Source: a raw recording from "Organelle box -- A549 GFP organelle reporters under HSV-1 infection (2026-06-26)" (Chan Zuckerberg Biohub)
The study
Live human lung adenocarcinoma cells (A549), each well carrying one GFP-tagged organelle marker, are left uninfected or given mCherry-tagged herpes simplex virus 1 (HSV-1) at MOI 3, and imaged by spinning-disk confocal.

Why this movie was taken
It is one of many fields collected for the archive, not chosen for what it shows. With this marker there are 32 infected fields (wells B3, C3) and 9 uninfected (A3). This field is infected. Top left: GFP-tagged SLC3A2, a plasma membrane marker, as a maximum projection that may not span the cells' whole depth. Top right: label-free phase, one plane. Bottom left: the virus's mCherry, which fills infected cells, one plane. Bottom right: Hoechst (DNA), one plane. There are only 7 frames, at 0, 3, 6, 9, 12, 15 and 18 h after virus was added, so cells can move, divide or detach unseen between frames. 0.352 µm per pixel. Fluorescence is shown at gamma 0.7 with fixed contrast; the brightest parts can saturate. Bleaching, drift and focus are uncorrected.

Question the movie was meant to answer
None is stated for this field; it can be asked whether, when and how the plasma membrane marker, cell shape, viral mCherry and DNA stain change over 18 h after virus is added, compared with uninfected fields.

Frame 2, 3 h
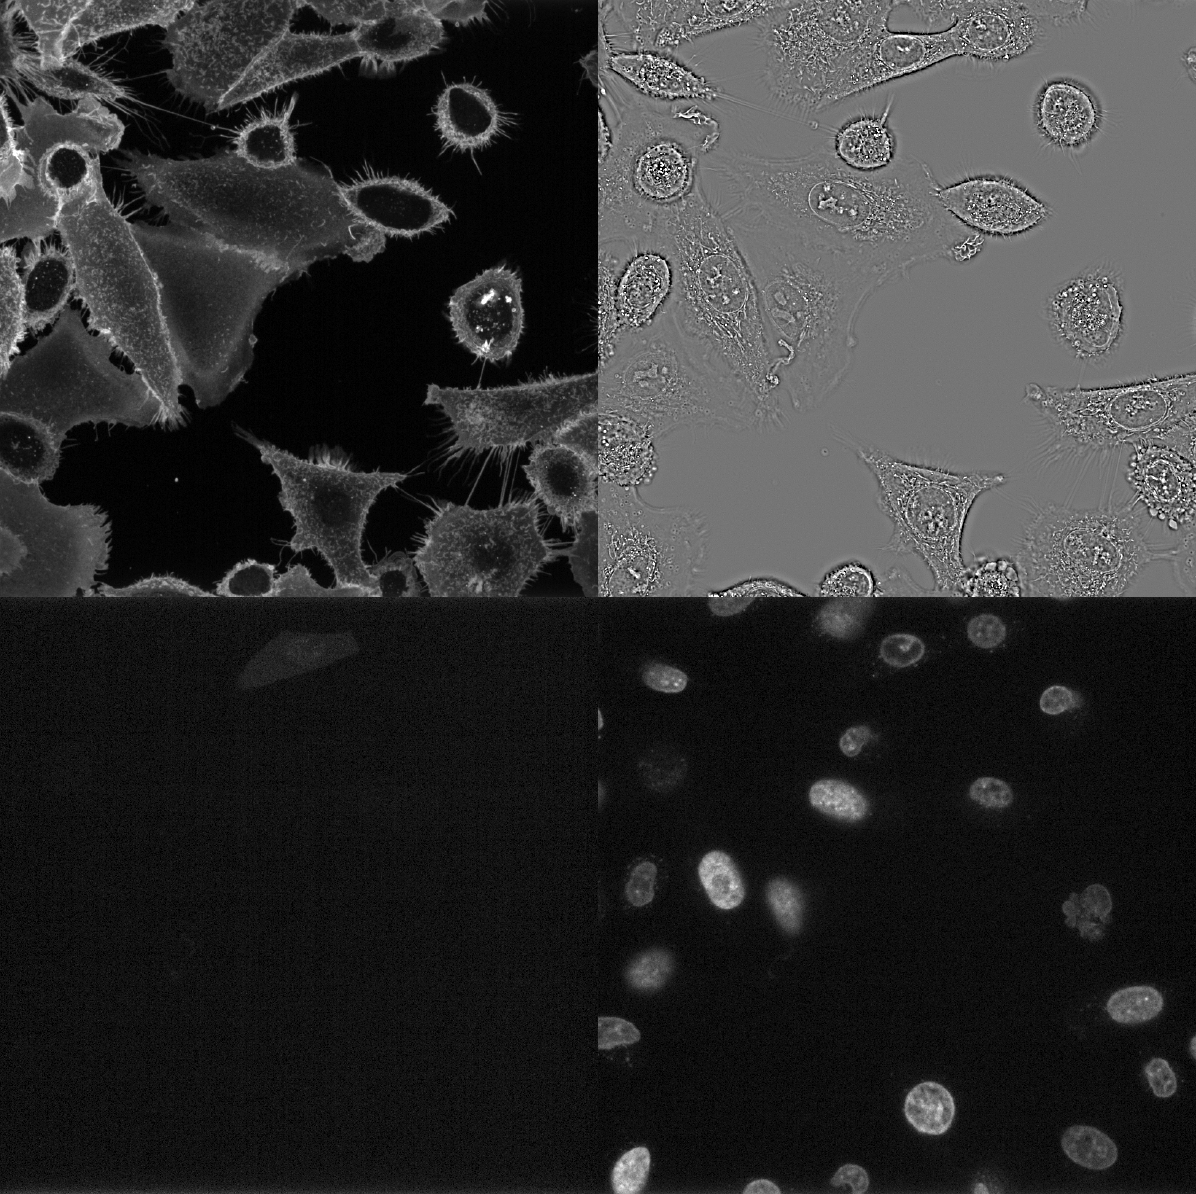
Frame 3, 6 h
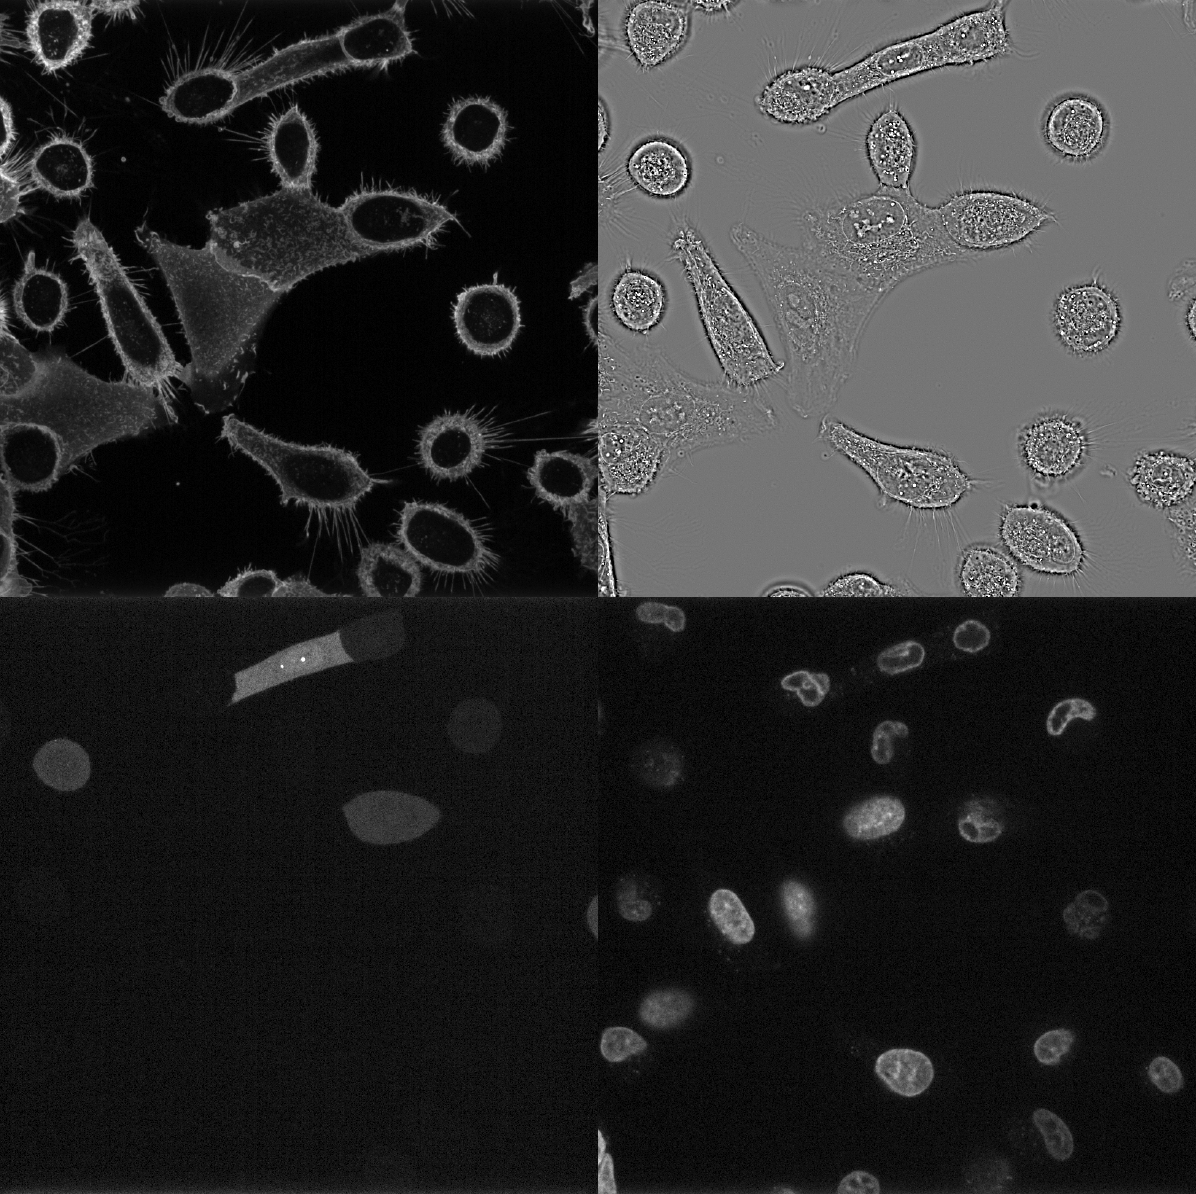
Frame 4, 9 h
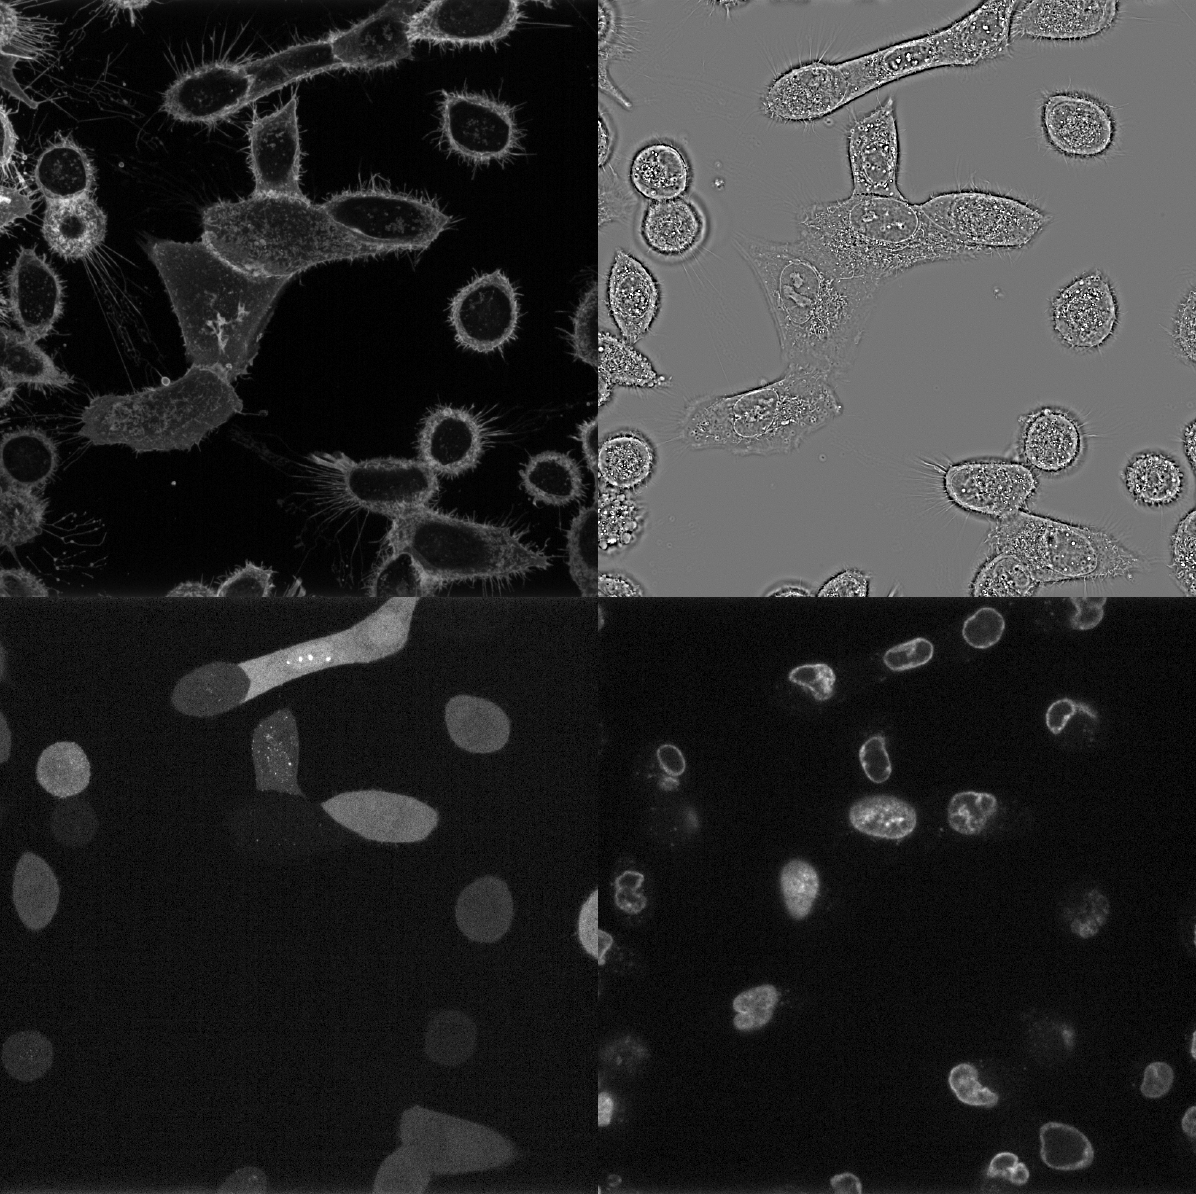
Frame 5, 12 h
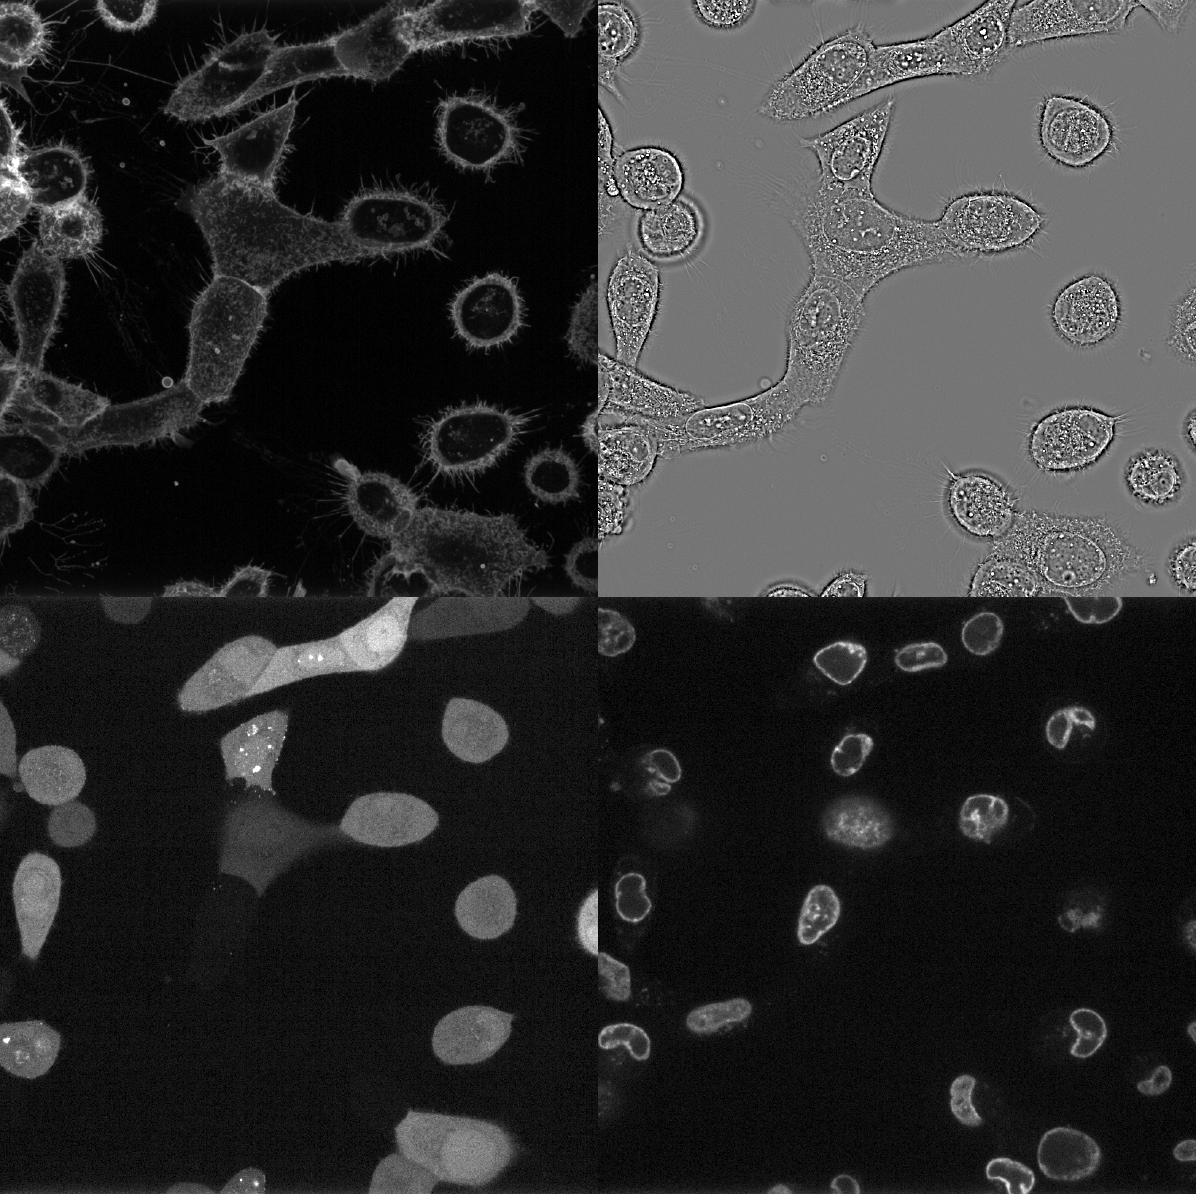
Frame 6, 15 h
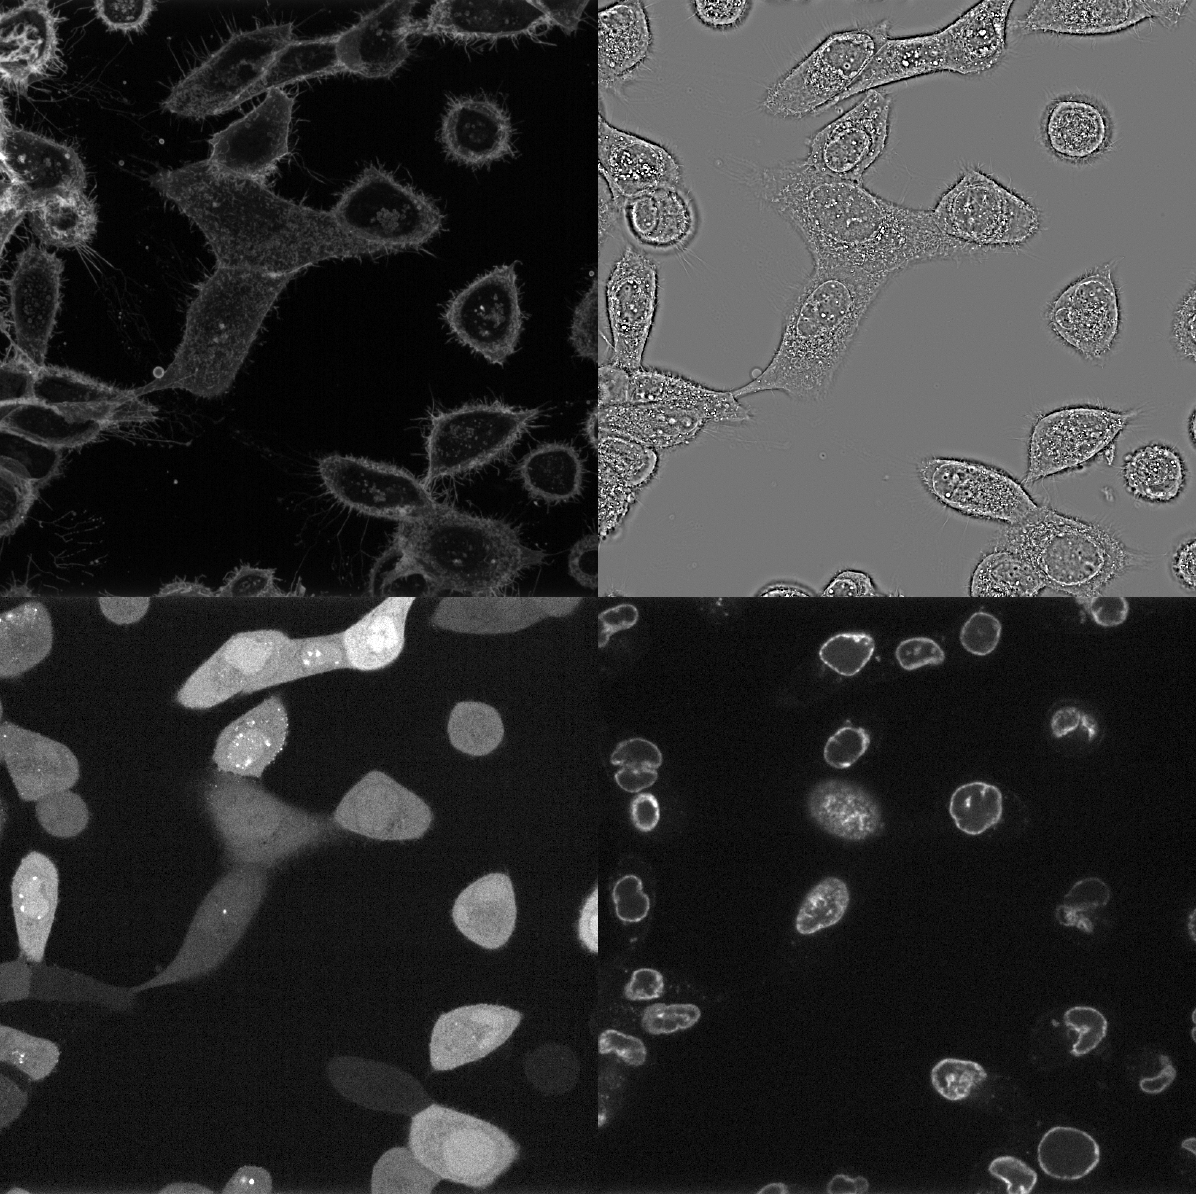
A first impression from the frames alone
Cells lose spreading before viral mCherry is detectable, and the flattest cells express last. Seen: several cells are already round or spindle-shaped at 3 h, when only one cell is mCherry-positive. At least three of them turn positive at 6 h. The contracted cell with the bent nucleus stays at background through 9 h. The broad and flattest cells turn clearly positive only at 12-15 h. Per the notes, uninfected cells at 3 h stay flat unless dividing. Inference: an entry-stage or immediate-early effect may loosen adhesion before the reporter matures, a soluble or inoculum factor may contract cells whether or not they are infected, or spread cells may be slower to infect. The bent-nucleus cell's many hours of contraction without reporter suit an inoculum or bystander effect as well as they suit slow infection.

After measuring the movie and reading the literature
Infected cells shrink before viral red appears
In wells given herpes virus about half of the lung cells not yet showing the virus's red marker had already pulled in by 3 hours, and all 8 such cells followed in the main field later turned red; how flat a cell was at 3 hours did not reliably predict when.

What cannot be tested comes first: there is no mock inoculum, inactivated virus or immediate-early marker, so the cause of the contraction is unknown. The reader's first claim, that cells lose spreading before viral mCherry is visible, holds. The second, that the flattest cells express last, fits two cells with corrected times but failed as a rule.

Contraction was scored by phase texture inside each cell. At 3 h, 40 of 83 mCherry-negative cells in four infected fields were contracted, against 4 of 35 cells in two uninfected fields; at 6 h, 54 of 71 against 1 of 34. Covered area shrinks to 9 h in 4 of 4 infected fields and grows in 2 of 2 controls. In the main field all 8 of 8 contracted negative cells later turned positive, four by 6 h, three by 9 h, one by 15 h (hand count). The bent-nucleus cell, offered as a bystander, is dark to 12 h but positive at 15 h and bright at 18 h.

Across fields, 47 of 82 tracked cells turned positive, 34 were lost first, and one stayed negative to the end; that one was contracted. Later positivity does not prove infection at 3 h.

Spreading at 3 h does not predict onset within fields (texture rho -0.07, p 0.68; area p 0.76). Group medians lean the expected way, and one shape measure reaches p 0.025 pooled, carried by one field. In the main field 4 of 8 contracted and 0 of 4 followed less-contracted negatives were positive by 6 h, too few to decide. Lost tracks limit power, and thin cells may read dim in a single plane.

Could imaging produce the contraction? The GFP projection misses thin lamellae at 0 h, so GFP area was not used. Infected wells seem refocused by 3 h, controls by 6 h; controls keep low texture through that change (14.4 to 14.6, 14.9 to 16.4) against 25.5-29.8 in infected fields at 3 h. Focus may still contribute to the 0 h difference.

The simplest account (inference) is early HSV-1 cytopathic retraction visible before the reporter accumulates, plus ordinary spread in onset. Onset varying by more than 3 h is published. HSV-1 cytopathic change is known, reported from 8-10 h in HeLa, and in HeLa size does not correlate with viral expression. ICP0 is a candidate, present by 3 h and able to dismantle microtubules in other cells.

Against it, infected wells are already more contracted at 0 h (22/92 versus 0/34), some cells stay contracted 9 h or more before mCherry, and all controls come from one well not stated to be mock-inoculated. What is left as new is only the order, contraction before reporter, in A549 in two infected wells.

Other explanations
(a) Inoculum, medium-change or well effect regardless of infection, about 20% as main cause. For: difference already at 0 h; contracted cells dark until 15 h; one contracted cell never positive; record does not say the A3 wells were mock-inoculated and all controls are one well. Against: contraction deepens to 6 h and persists to 18 h; most tracked-through cells turn positive.
(b) Entry- or tegument-stage effect without new viral gene expression, about 15% as sole cause: compatible, not separable without inactivated virus.
(c) Spread cells slower to infect or express (separate question), about 15%: suggested by onset-group medians and B_3_11, not supported within fields (rho -0.07, p 0.68); 34 lost tracks reduce power and may bias, because moving cells are lost.
(d) Optical: mCherry is one plane, so thin cells read dimmer and could seem late; but the flattest cell goes from 4.8 to 49 between 12 and 15 h while still comparatively spread, so thickness is not the whole reason.
(e) Focus or projection: the GFP projection misses lamellae at 0 h, and infected wells appear refocused by 3 h but controls only by 6 h. Against this as the cause: when controls pass the same change (3 to 6 h) their median texture stays 14.4 to 14.6 and 14.9 to 16.4, versus 25.5-29.8 in infected fields at 3 h. It could contribute to the 0 h difference.
(f) Mitotic rounding: unlikely for most, since nuclei look interphase (judged by eye, not counted).

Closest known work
Nearest: PMC6249643 (opened, passages read): HSV-1-GFP in HeLa, cytopathic effect from 8-10 h; same kind of change, later, sparse times, not ordered against the reporter per cell. PMC5671993 (opened): mCherry HSV-1 at MOI 5 in Vero, single-cell onset mostly 100-300 min with more than 3 h spread; same onset variation, passages read do not relate it to spreading. PMC10374626 (opened): HeLa, one subpopulation with higher viral expression is smaller and rounder, but cell size does not correlate with viral expression; agrees with the weak relation here; fixed cells. PMC5215335 (opened): HSV-1 lacking pUL7/pUL51 rounds faster, with focal adhesions lost by 8 h, while wild-type largely keeps them at 8 h in fibroblasts. PMC2882321 (opened): ICP0 dismantles microtubules; a candidate means, not cell spreading. PMC8500954, PMC10385634 (opened): RhoA/stress-fibre and Rap1b/Rac1/Cdc42 changes after infection, no order against a reporter. PMC9262197 (opened): microtubules closely packed at 6 h; fixed cells. PMC8310316 (opened): chromatin condensation before membrane permeabilisation in plaques; not spreading. Left as new: only the per-cell order, contraction at 3 h before visible viral mCherry, in A549.

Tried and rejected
GFP footprint as spread measure: rejected for 0-3 h because the 0 h projection misses lamellae. mCherry threshold 2.5: rejected after false positives in uninfected fields; 6 used. Uninfected 15-18 h mCherry values are inflated because almost no background is left outside the mask, and were not used. Sub-threshold mCherry at 3 h: interior cells average 0.27, 0.47, -2.27, 0.04 in infected and -0.72, 0.15 in uninfected fields, so no field-wide hidden signal, though a few cells are faint at raised gain. Watershed cell area is unreliable where cells touch, which weakens the area test. Automated tracking lost 34 of 82 cells; named cells were rechecked by position.

